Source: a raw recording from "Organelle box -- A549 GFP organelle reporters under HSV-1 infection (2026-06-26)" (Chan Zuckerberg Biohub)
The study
Live A549 human lung adenocarcinoma cells, each well carrying one GFP-tagged organelle marker, are left uninfected or infected with mCherry-tagged herpes simplex virus 1 (HSV-1) at MOI 3 and imaged on a spinning-disk confocal every 3 h.

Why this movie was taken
It is one of 9 uninfected control fields (well A5) for the G3BP1 marker, to be compared with 32 infected fields (wells B5, C5); it was not chosen for what it shows. Four panels of one field: top left, GFP-tagged G3BP1 (stress-granule marker), archive maximum projection that may not span the whole cell depth; top right, label-free phase, one plane; bottom left, viral mCherry channel, one plane (no virus in this well); bottom right, Hoechst (DNA), one plane. 0.352 µm per pixel. Seven frames at 0, 3, 6, 9, 12, 15 and 18 h after virus was added to the infected wells; cells can move, divide or detach unseen between frames. Fixed contrast, gamma 0.7; the brightest parts can saturate. No correction for bleaching, drift or focus.

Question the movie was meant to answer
Without virus, where is G3BP1 in the cells, and do its distribution, the cells or their nuclei change over 18 h?

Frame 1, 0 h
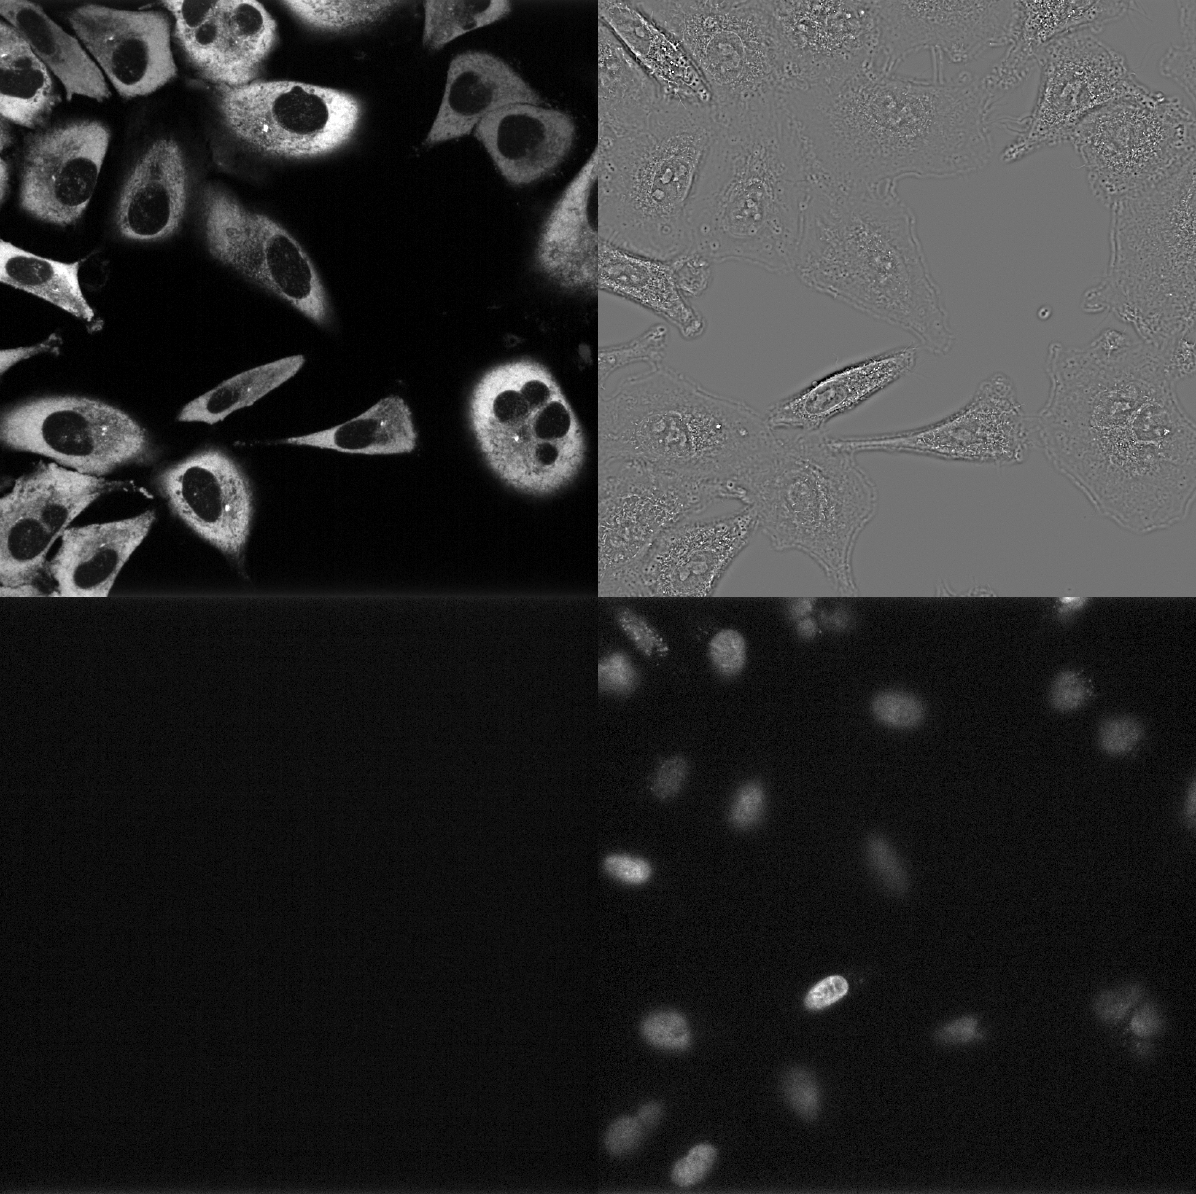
These A549 cells hold G3BP1 in its resting state, dissolved through the cytoplasm. G3BP1 is an RNA-binding protein. From other work, when stress stalls translation, often through eIF2α phosphorylation, mRNAs released from ribosomes let G3BP1 condense with them into many cytoplasmic stress granules (PMC10824102), which dissolve once translation recovers. HSV-1 can activate the sensor PKR but also carries proteins that counter it, such as Us11 and ICP34.5 (PMC7101438), so infected wells could go either way; this virus-free well shows what culture and imaging alone do.

Here G3BP1-GFP fills the cytoplasm of every labelled cell and is largely excluded from the nuclei, which stand out as dark ovals matching the Hoechst signal. Several cells carry one or a few bright dots, often beside the nucleus. That is too few for a typical stress-granule response; they could be small condensates, tag aggregates or centrosome-associated material, and this marker alone cannot decide. Expression differs between cells.

The cells are mostly spread and adherent around open substrate, with a few narrow or tailed ones that may be migrating. At least three have several nuclei or nuclear lobes, probably from earlier faulty divisions, since no virus is present to fuse cells. One spindle-shaped cell has a strikingly Hoechst-bright nucleus. In a thick, narrow cell the nucleus probably sits squarely in the single Hoechst plane, while most others are blurred, so brightness alone does not show compacted chromatin. The viral channel is empty, as expected.

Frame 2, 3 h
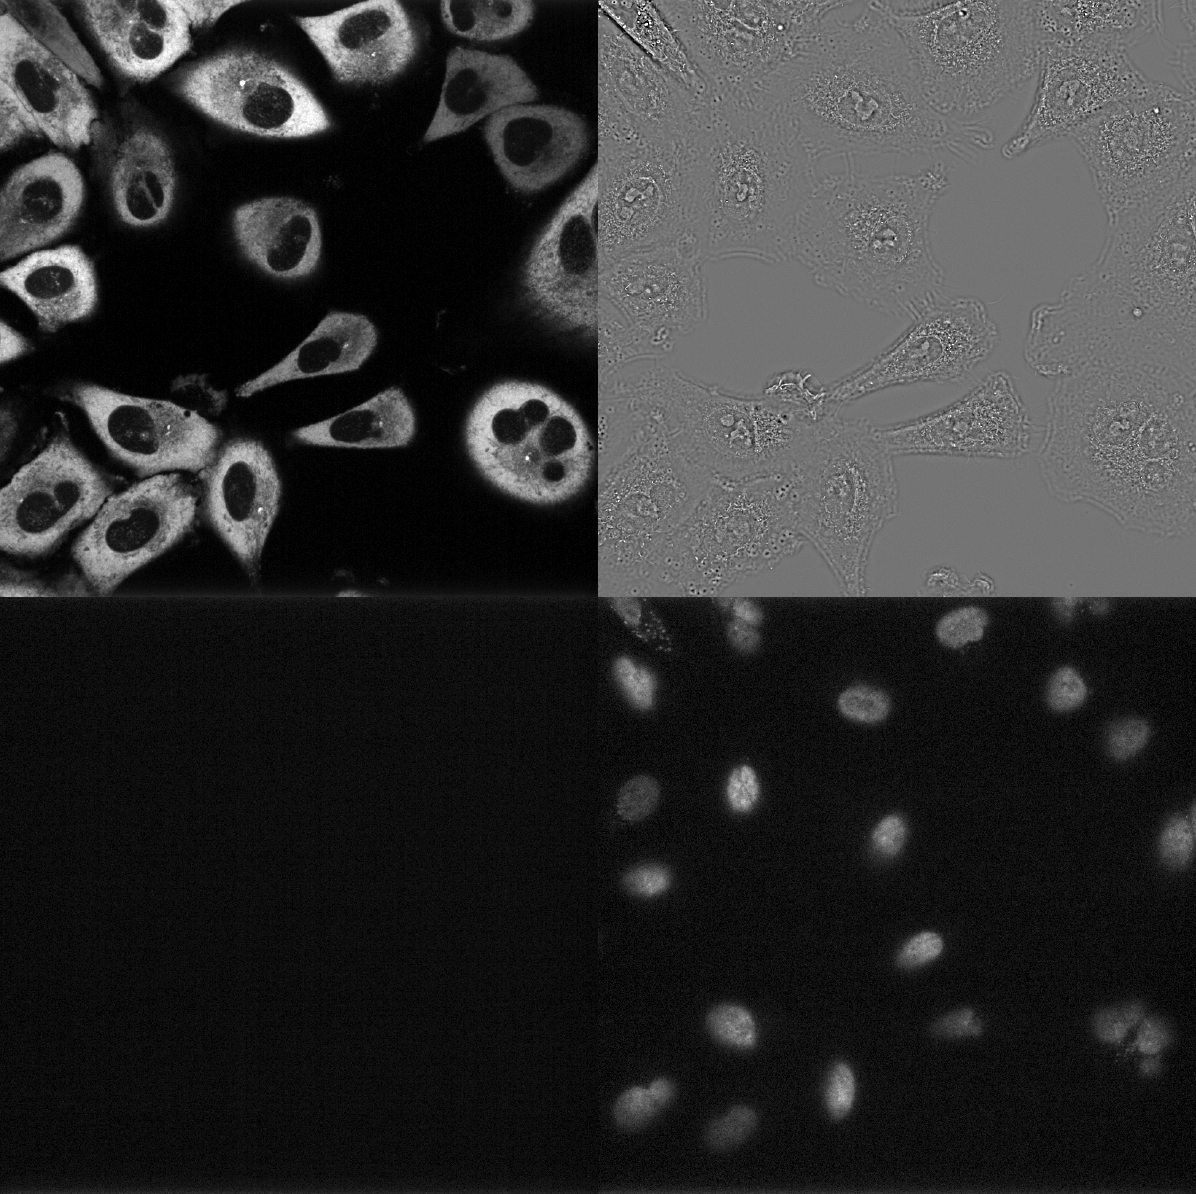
G3BP1 stays dispersed through the cytoplasm while the cells reshape and crawl, so three hours of culture and imaging have not triggered a stress-granule response. The bright dots remain one or a few per cell. In the two wedge-shaped cells bordering the open substrate, a dot lies between the nucleus and the broad edge. That position would fit centrosome-associated material, but does not prove it.

The former spindle-shaped cell has shifted toward open substrate and spread into a broad front with a narrow tail, probably as actin-driven protrusion and new adhesions flattened it. Its nucleus leaves a larger G3BP1-free oval, probably because less cytoplasm now lies over it, but its Hoechst outline has hardly changed, at about 110 µm² before and 100 µm² now. Its Hoechst peak has dropped by over a third as its edge blurred, so the nucleus probably moved relative to the single plane, and the movie gives no good evidence of chromatin decompacting. The other wedge-shaped cell has shortened its tail while its front barely moved, which suggests rear detachment and contraction.

One cell now has a line of G3BP1 crossing its nucleus, probably cytoplasm in a fold of the nuclear envelope.

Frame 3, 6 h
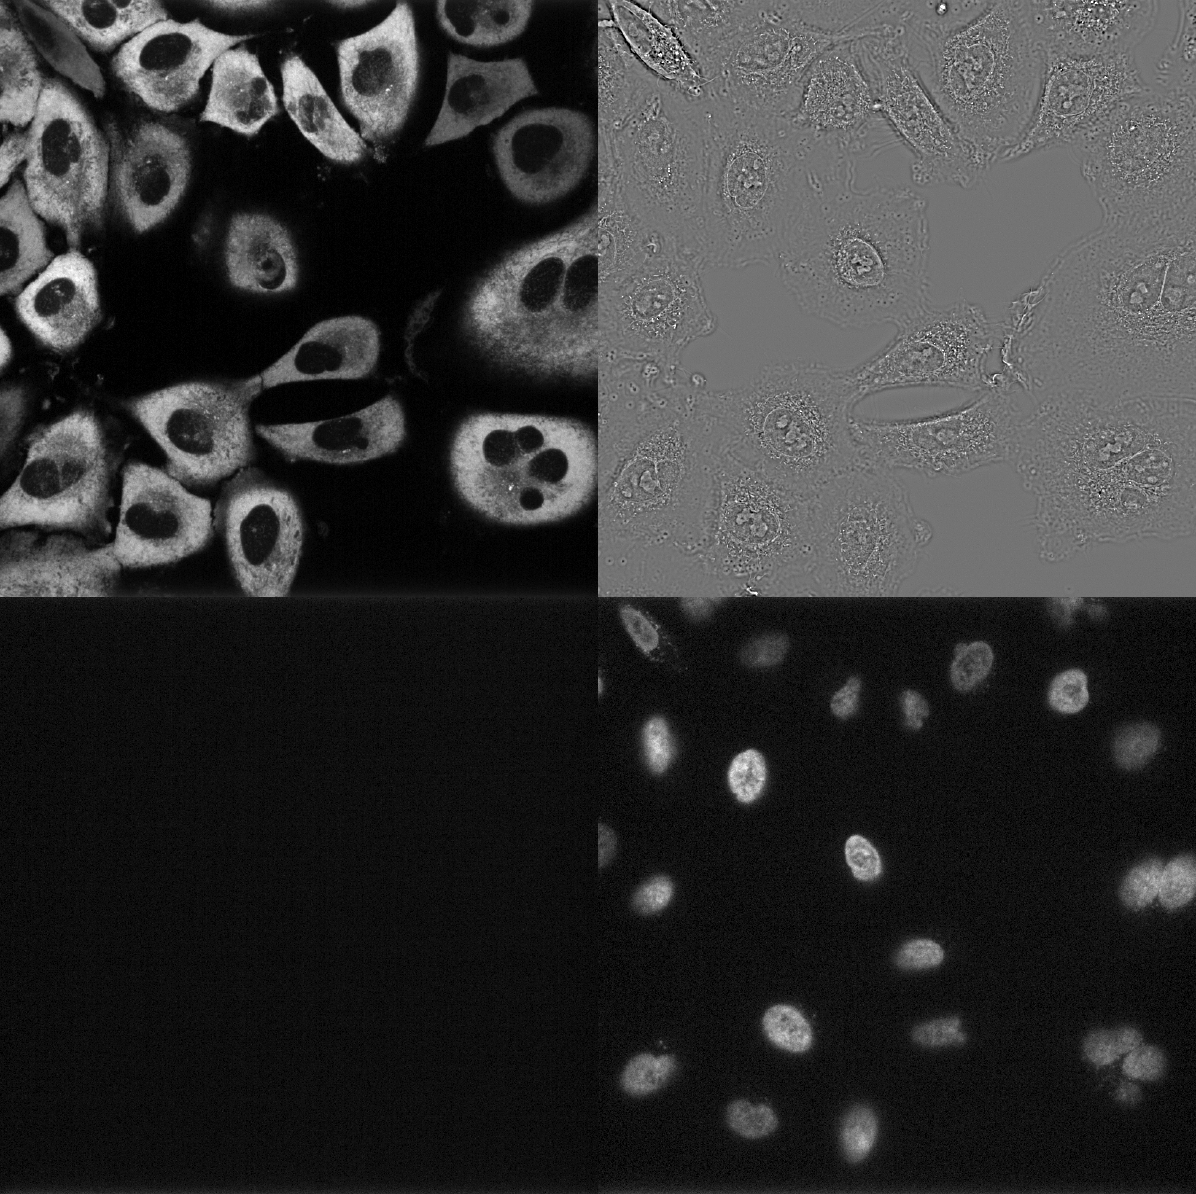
G3BP1 remains dispersed at 6 h, with only sparse dots, so these cells show no stress-granule response while they crawl and probably proliferate. Where one large lens-shaped cell lay near the upper edge, there are now two smaller cells with small nuclei, still touching at a compact bright point in phase. They are probably its daughters, joined by a midbody remnant, though mitosis itself fell between frames.

The two wedge-shaped cells have broadened, and their margins now enclose a lens-shaped gap of bare substrate; one tail meets a neighbour. The lower cell's dot now lies beside the nucleus rather than ahead of it, and the upper cell's is no longer distinct, which weakens the front-side pattern I noted.

The line across one nucleus has gone, while G3BP1 now covers much of the central cell's nucleus. The Hoechst and phase images still show a complete oval there, and the weak centre of its Hoechst signal lies where phase shows nucleoli, which hold little DNA. The patch is therefore probably cytoplasm above or below the nucleus, or a shallow dent in it, rather than a hole through it. Such overlaps seem to change within hours without virus. The large cell entering at the side shows two nuclei.

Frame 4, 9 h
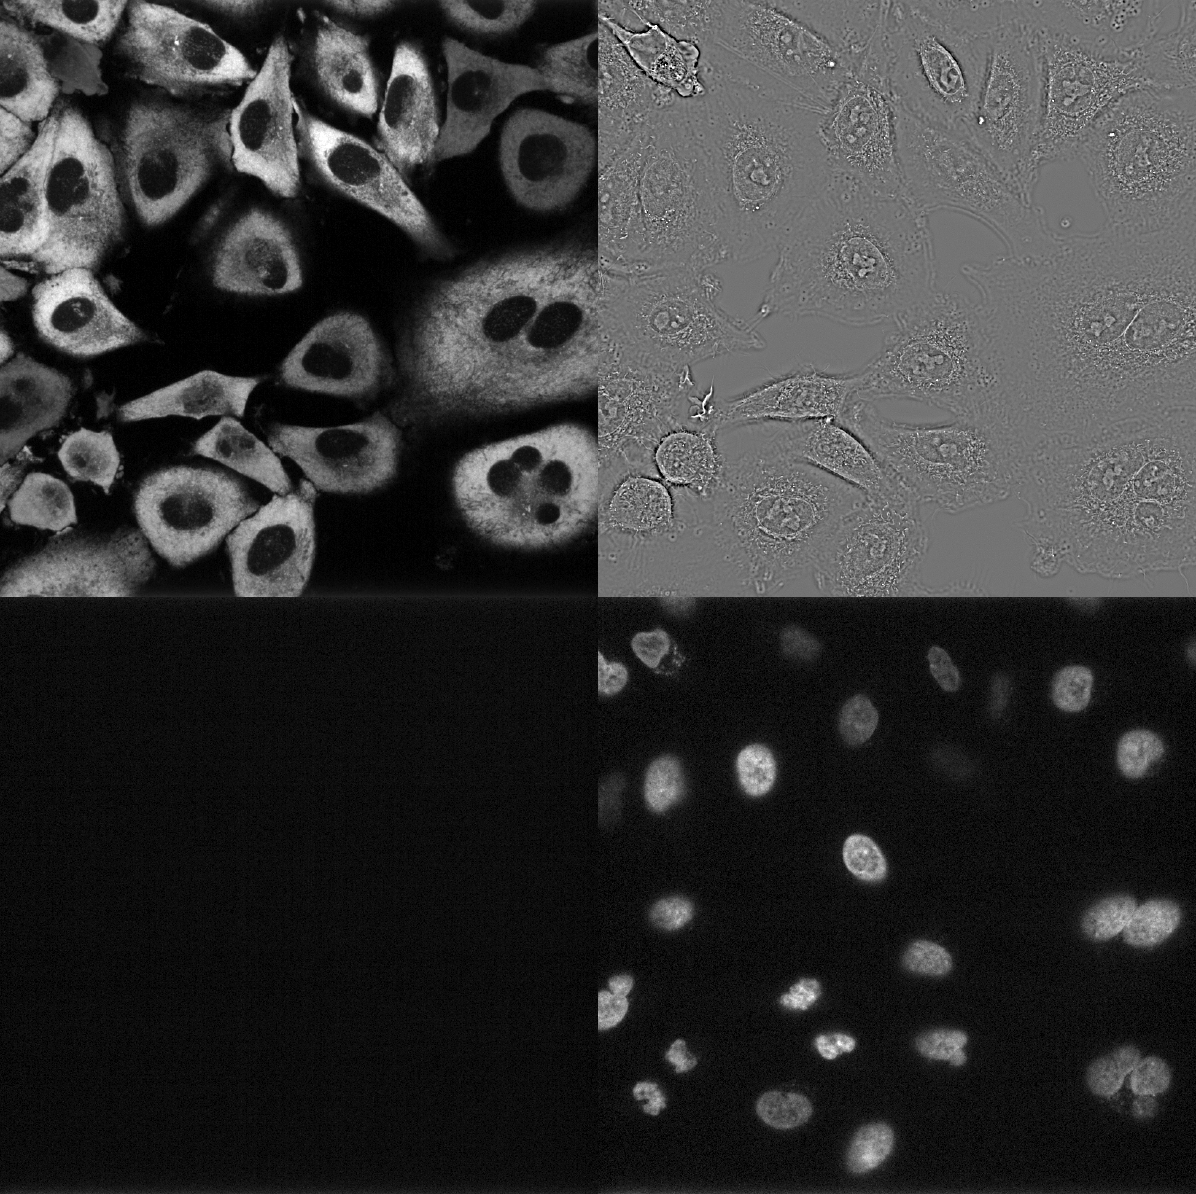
Cells are dividing, and G3BP1 stays dissolved through it. Where two single cells lay at the lower left at 6 h, there are now two pairs of small cells with small, lumpy nuclei, probably daughters reforming their nuclei after mitosis. One pair is still rounded and phase-bright, while the other has already spread into elongated shapes, so it probably divided earlier or flattened faster. A third pair of narrow cells, with a phase-bright point between them, has probably replaced a large cell near the upper edge.

The new daughters' nuclei look less empty of G3BP1, most likely because thick cytoplasm lies over them in the projection, though incomplete re-exclusion after mitosis is possible. The pair noted at 6 h has spread and enlarged its nuclei, supporting a recent division.

The wedge-shaped cells have narrowed their gap as the binucleate cell spreads toward it. The cytoplasm overlapping the central cell's nucleus has changed shape, and the four-lobed cell keeps its lobes and sparse dots. At the upper left, a dim, narrow cell has begun to bulge with surface blebs, which can accompany contraction, injury or early death, and this frame does not say which.

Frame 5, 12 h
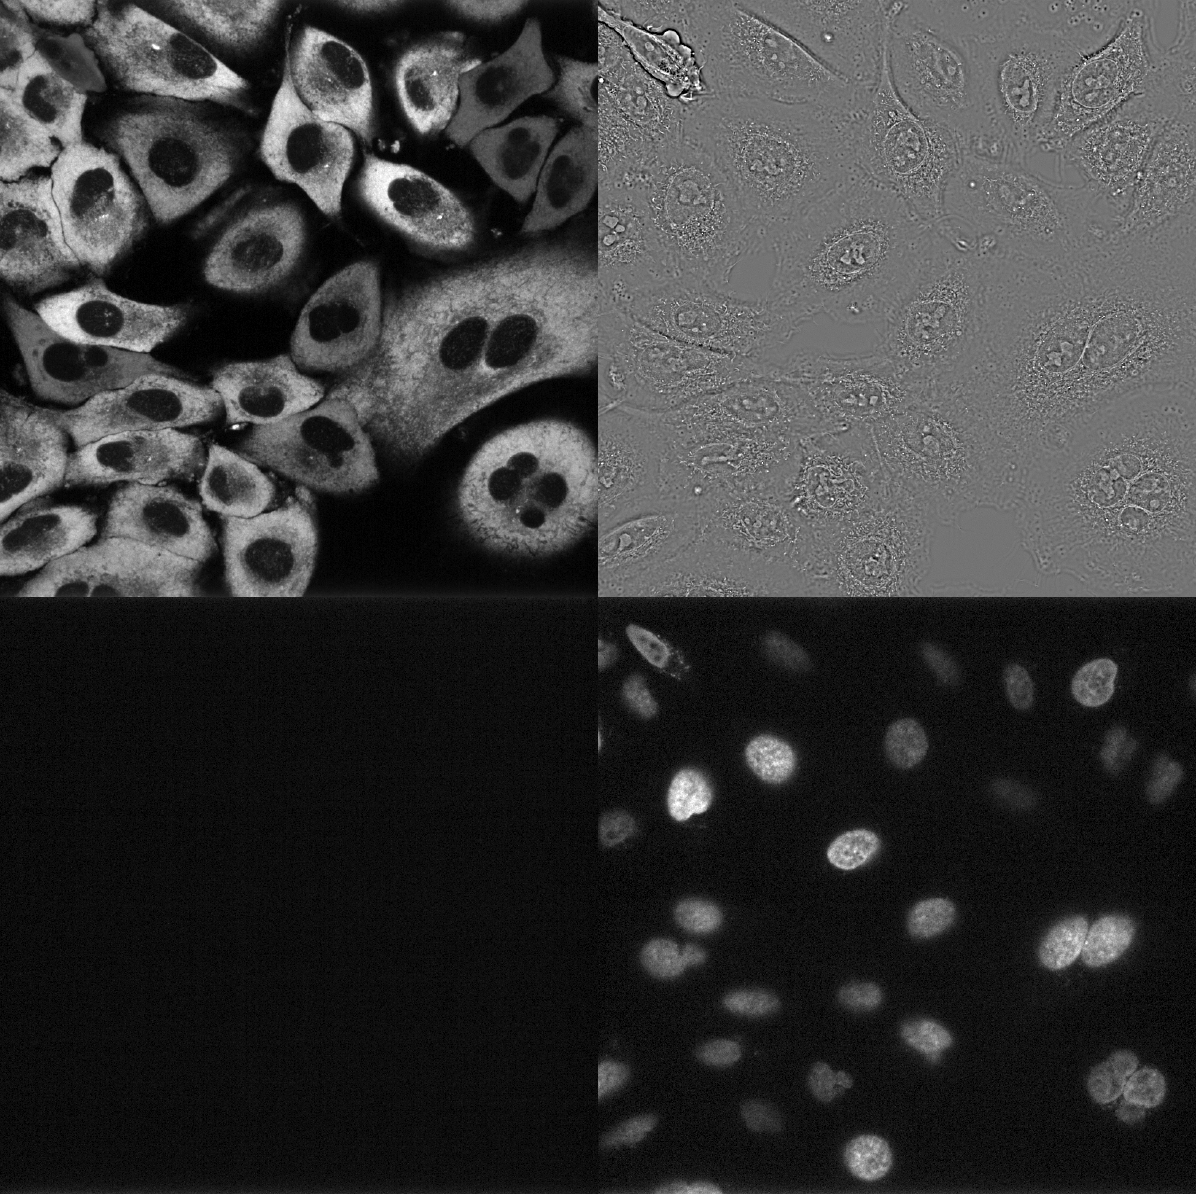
The daughter cells are leaving mitosis behind: they flatten, rebuild interphase nuclei and fill the crowded lower-left area. No rounded cells remain there. Spread cells now meet along narrow borders, and most nuclei have become smooth ovals that exclude G3BP1 again. The faint nuclear G3BP1 I noted at 9 h was therefore temporary, though thick overlying cytoplasm and delayed re-exclusion both still fit. Near the right edge, two smaller cells with equally low G3BP1 have replaced one large cell, probably by another division between frames.

The binucleate cell has pushed a broad sheet of cytoplasm between the two wedge-shaped cells, and together with a spreading daughter it has nearly closed their gap. The cytoplasm overlapping the central cell's nucleus has largely cleared, while other nuclei remain lobed.

G3BP1 stays dispersed. One cell on the left shows a small cluster of dots beside its nucleus, too local to suggest a field-wide stress-granule response.

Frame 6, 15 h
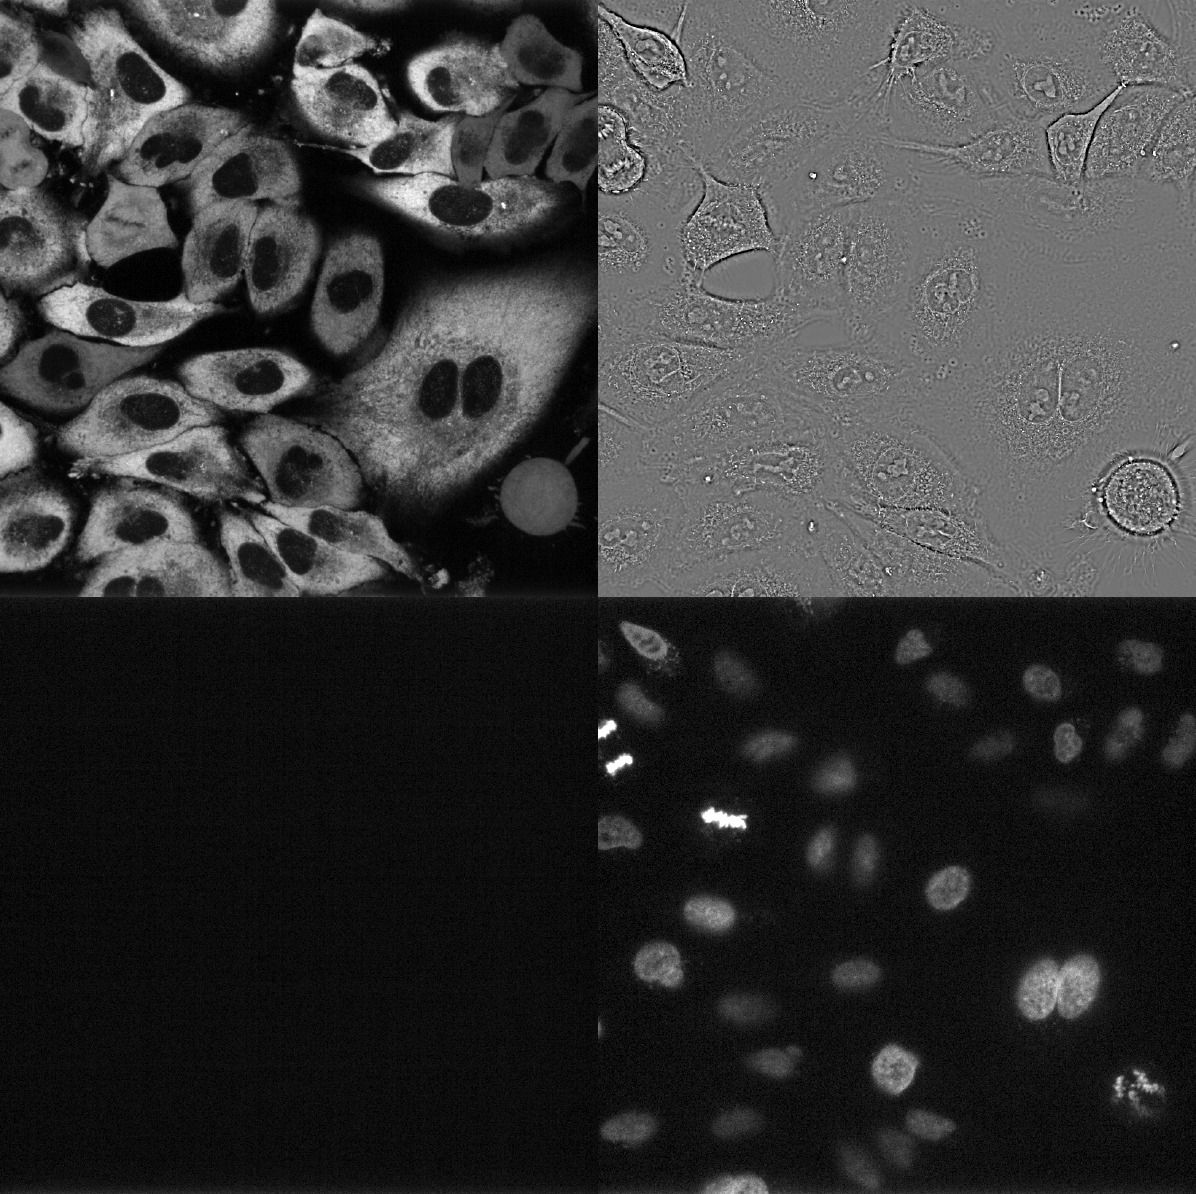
This frame catches a burst of division, and G3BP1 stays dissolved through it. The four-lobed cell has rounded up, held by retraction fibres, and its nuclear lobes have given way to scattered, condensed chromosomes. This is probably prometaphase, so its odd nucleus did not stop it entering division, though it may segregate chromosomes poorly. A less rounded cell on the left carries a metaphase-like plate, and at the left edge a pinching cell has two separated chromosome masses, as in late anaphase or telophase.

With the nuclear envelope apparently broken down, G3BP1 spreads across these cells, kept out only where chromosomes occupy space. No dots are visible in them. The plate-bearing cell is probably the one with the dot cluster at 12 h, so that cluster may have dissolved on mitotic entry. The dimmer signal in rounded cells may reflect incomplete sampling of their depth.

At least four other cells have probably divided since 12 h. Two mirror-image daughters with small nuclei replace the central cell, with a compact bright point in phase between them. The large cell above it, one near the lower edge and a dim one at the upper right have each given way to two smaller cells, the last pair still joined by a thin bridge. Each pair matches its parent's G3BP1 level, and all have rebuilt nuclei that exclude it. The binucleate cell remains in interphase.

